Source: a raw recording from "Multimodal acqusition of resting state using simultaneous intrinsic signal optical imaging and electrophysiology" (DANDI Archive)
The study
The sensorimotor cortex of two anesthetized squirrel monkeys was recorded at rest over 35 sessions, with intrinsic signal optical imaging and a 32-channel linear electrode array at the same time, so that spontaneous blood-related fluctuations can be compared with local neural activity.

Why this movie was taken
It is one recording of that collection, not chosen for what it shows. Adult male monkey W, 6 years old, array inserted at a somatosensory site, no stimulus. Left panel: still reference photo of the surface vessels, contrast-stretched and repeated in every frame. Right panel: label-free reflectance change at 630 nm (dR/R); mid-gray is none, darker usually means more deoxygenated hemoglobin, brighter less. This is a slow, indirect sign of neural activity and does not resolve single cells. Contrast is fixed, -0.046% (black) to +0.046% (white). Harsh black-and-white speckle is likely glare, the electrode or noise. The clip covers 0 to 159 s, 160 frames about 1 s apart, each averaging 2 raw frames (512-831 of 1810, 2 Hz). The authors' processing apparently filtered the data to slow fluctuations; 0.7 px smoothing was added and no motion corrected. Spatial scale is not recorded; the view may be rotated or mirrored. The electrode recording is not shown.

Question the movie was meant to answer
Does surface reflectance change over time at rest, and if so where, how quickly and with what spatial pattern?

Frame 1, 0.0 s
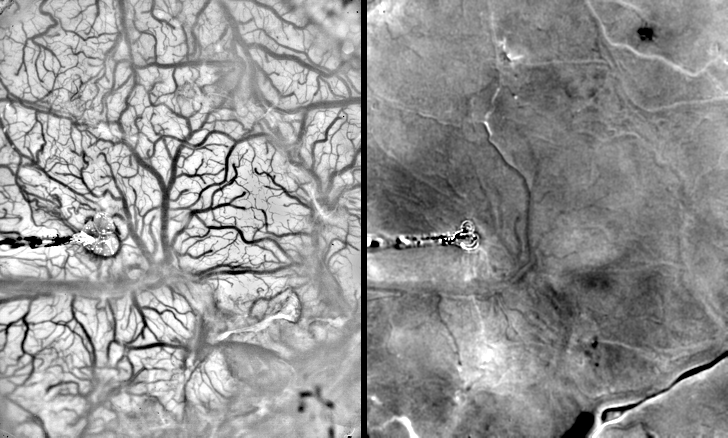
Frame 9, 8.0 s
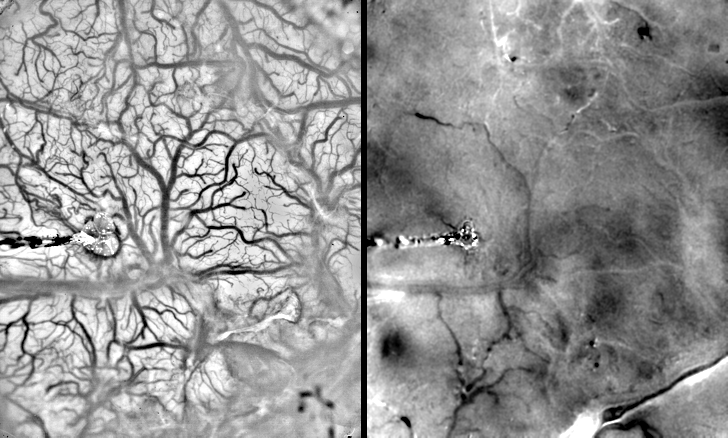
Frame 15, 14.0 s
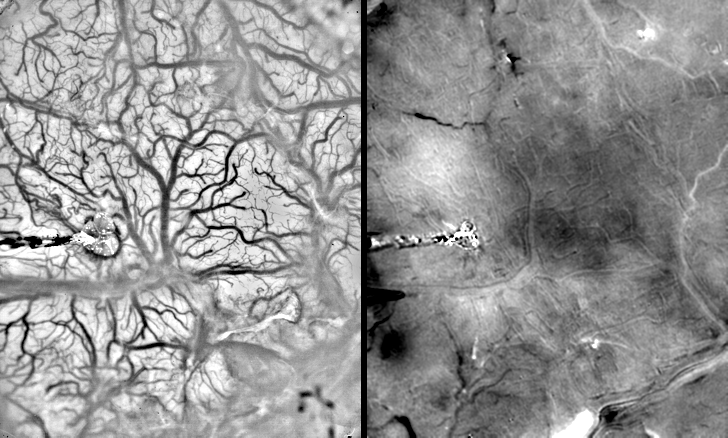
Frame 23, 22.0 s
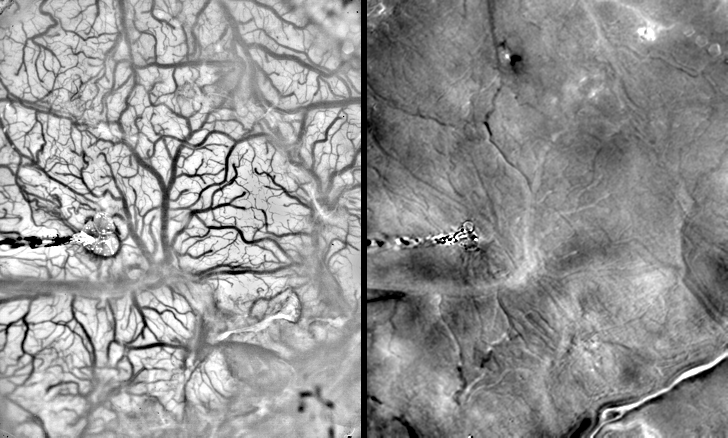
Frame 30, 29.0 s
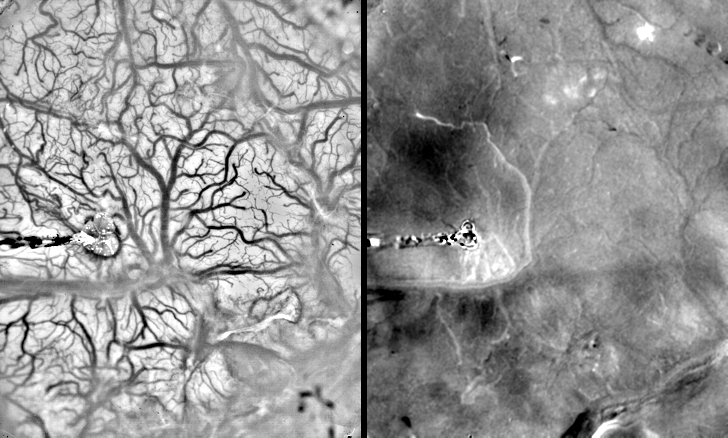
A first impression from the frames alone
Oxygenation patterns may repeatedly drift in one direction, away from the fork, and not only in the large event. Seen: at 0-9 s dark tissue retreats from the shaft region to a remnant at the edge while a surplus appears behind it by 13-14 s. At 52-59 s a surplus drifts away from the fork with a deficit on its fork side. At 68-70 s a surplus shrinks toward the edge as a dark band grows on its fork side, and this becomes the large deficit and then the trailing surplus. The notes treat only the 71-86 s event as travelling. Inference: a preferred direction would point to a fixed gradient, such as a feeding artery's reach, phase-coupled arterioles or a cortical connection pattern. The focus at 29-31 s seems to clear mostly in place, so this is not universal.

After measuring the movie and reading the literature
Do resting oxygenation patches drift one way?
In an anesthetized monkey's resting cortex one large blood-oxygen event clearly slid across the surface and 7 of 11 smaller changes slid roughly the same way, but 3 went back, chance could give that count, and a strip of the same cortex in another recording did not show it.

Slow oxygenation changes in resting cortex can stand still, swell and fade, or travel. The first reader proposed that in one patch, between a vessel fork and the left edge above the electrode shaft, they travel repeatedly away from the fork.

Two tests that the general claim needs came out against it. Without the large event, 7 of 11 extrema spread away, 3 toward and 1 stays in place, which surrogates match often enough (p=0.15). And in the one other movie that covers part of this cortex, a strip beside the fork has no drift away: 4 of 17 extrema go away and 9 toward. A third, the lag test on all 1810 raw frames, could not be run here.

What is seen is narrower. The named episodes are in the pixels: lags grow away from the fork at 0-22 s and 48-66 s, and most clearly in the large event, whose dark centre moves about 87 px in 10 s with a bright trail on a similar path. The scale is unknown, so no speed in mm/s can be given. The 29-31 s focus does not spread away, as the reader said.

Some measurements favour a real bias, and against my preferred reading. Event-free drift reaches p=0.016-0.045 when frames count equally, though 0.06-0.13 otherwise. Both event-free halves lean leftward (p=0.03), their flow maps correlate (p=0.013), and the strip beside the fork drifts away in both halves (p=0.02 each). Drift away also occurs at 95-125 s, which the reader did not cite, while 23-50 and 125-159 s go slightly back. All are uncorrected, from few cycles. The test is blunt: an injected wave at half strength went undetected.

Directed flow above surrogates also appears in two recordings from the other monkey, so it is not peculiar to this patch. Filtering and frame averaging could make the bright trail but should not make spatial lag (inference); the short excerpt could make chance agreement look like a rule.

I favour (about 55%) one travelling hemodynamic event on fluctuations of varying direction. A real bias in this recording is about 35%, and one fixed by anatomy about 20%. The cause is untested: the artery supplying the patch was not identified and the electrode data are not shown.

No source paper was found. The nearest work I opened is in rats, where slow vasomotion travels along the middle cerebral artery, proximal branch leading (PMC12715225). The clear event is a case of this known kind; a fixed direction remains unproven.

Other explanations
1. A real directional bias in this recording: about 35%, of which roughly 20 points for one fixed by anatomy (such as feeding order or phase-coupled arterioles) and 15 for one that lasts only for this session. For: split-half and near-fork strip results; rat vasomotion with the proximal artery branch leading (PMC12715225). Against: event count p=0.15; the strip in rec_16217876 has 4 away and 9 toward of 17, which speaks against a fixed cause; the fork vessel was not identified as a feeding artery.
2. Fixed direction from cortical connections or neural activity: about 5%; untestable without the electrode data.
3. Processing or motion: about 5%. The temporal filter and averaging of 2 raw frames, applied alike to all pixels, can turn a dark event into dark-then-bright and spread it into neighbouring seconds, but should not create spatial lag (inference). Clipping at the display limit flattens the large event's core and could shift its centroid, not its travel over 87 px (inference). Embossed vessels at about 86-100 s suggest slight motion, unlike a broad moving patch. The 160 s excerpt of 905 s can by itself make a few agreeing cycles look like a rule; this is the most serious limit.

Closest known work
Nearest: PMC12715225 (passages read): anesthetized rat cortex, optical hemodynamics with electrodes; slow vasomotion as a travelling wave aligned with middle cerebral artery branches, proximal leading by 0.95 s. Same: directed slow hemodynamic travel. Differs: rat, identified artery, averaged ~0.1 Hz oscillation. Left as new here: only one clear travelling event in one squirrel-monkey recording; the repeated direction is unproven.
PMC6099526 (passages read): human cortex, continuous phase variation in local regions, average wavefront velocity 0.8 mm/s, possible local propagating wave; unclear whether it has a direction. Differs: human, narrow-band Fourier phase.
PMC12159494 (passages read): rat functional ultrasound, inflammation-induced ~0.1 Hz travelling waves in both medio-temporal and reverse directions. Differs: induced inflammation.
PMC12361817 (passages read): mouse laser speckle, vasomotion propagating from arterial walls; its introduction says neighbouring arterioles may propagate in opposite directions.
PMC12096159 (not opened; abstract only): arteriolar vasomotion in a mouse disease model.
Broggini 2024 and Munting 2023 were seen only as reference titles, not read.

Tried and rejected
Kymographs along four lines. Hilbert phase-gradient flow with surrogates that randomise the phases of each spatial mode, keeping spatial pattern and spectrum but breaking lag. My first draft called 23-50 and 125-159 s 'the epochs the reader did not cite'; that omitted 95-125 s, which is also uncited and drifts away, so the selection argument was too strong and is withdrawn. Control lines: the right-field line leans the opposite way in most epochs, the lower-left line gives unstable lags. Positive control: an injected wave with amplitude factor 1.0 was recovered variably (0.14-0.59 deg/px), factor 0.5 was missed (about 0), so a weak bias would be missed. Cross-movie flow maps: main vs rec_16217872 r=0.25, p=0.13; main vs rec_16217876 r=-0.07, p=0.63; rec_16217872 vs rec_16217876 r=0.34, p=0.027, a hint of shared flow in other cortex, uncorrected. Net directed flow is not special to this patch: both monkey-CS movies also exceed surrogates on average. SIFT registration failed; template matching replaced it.

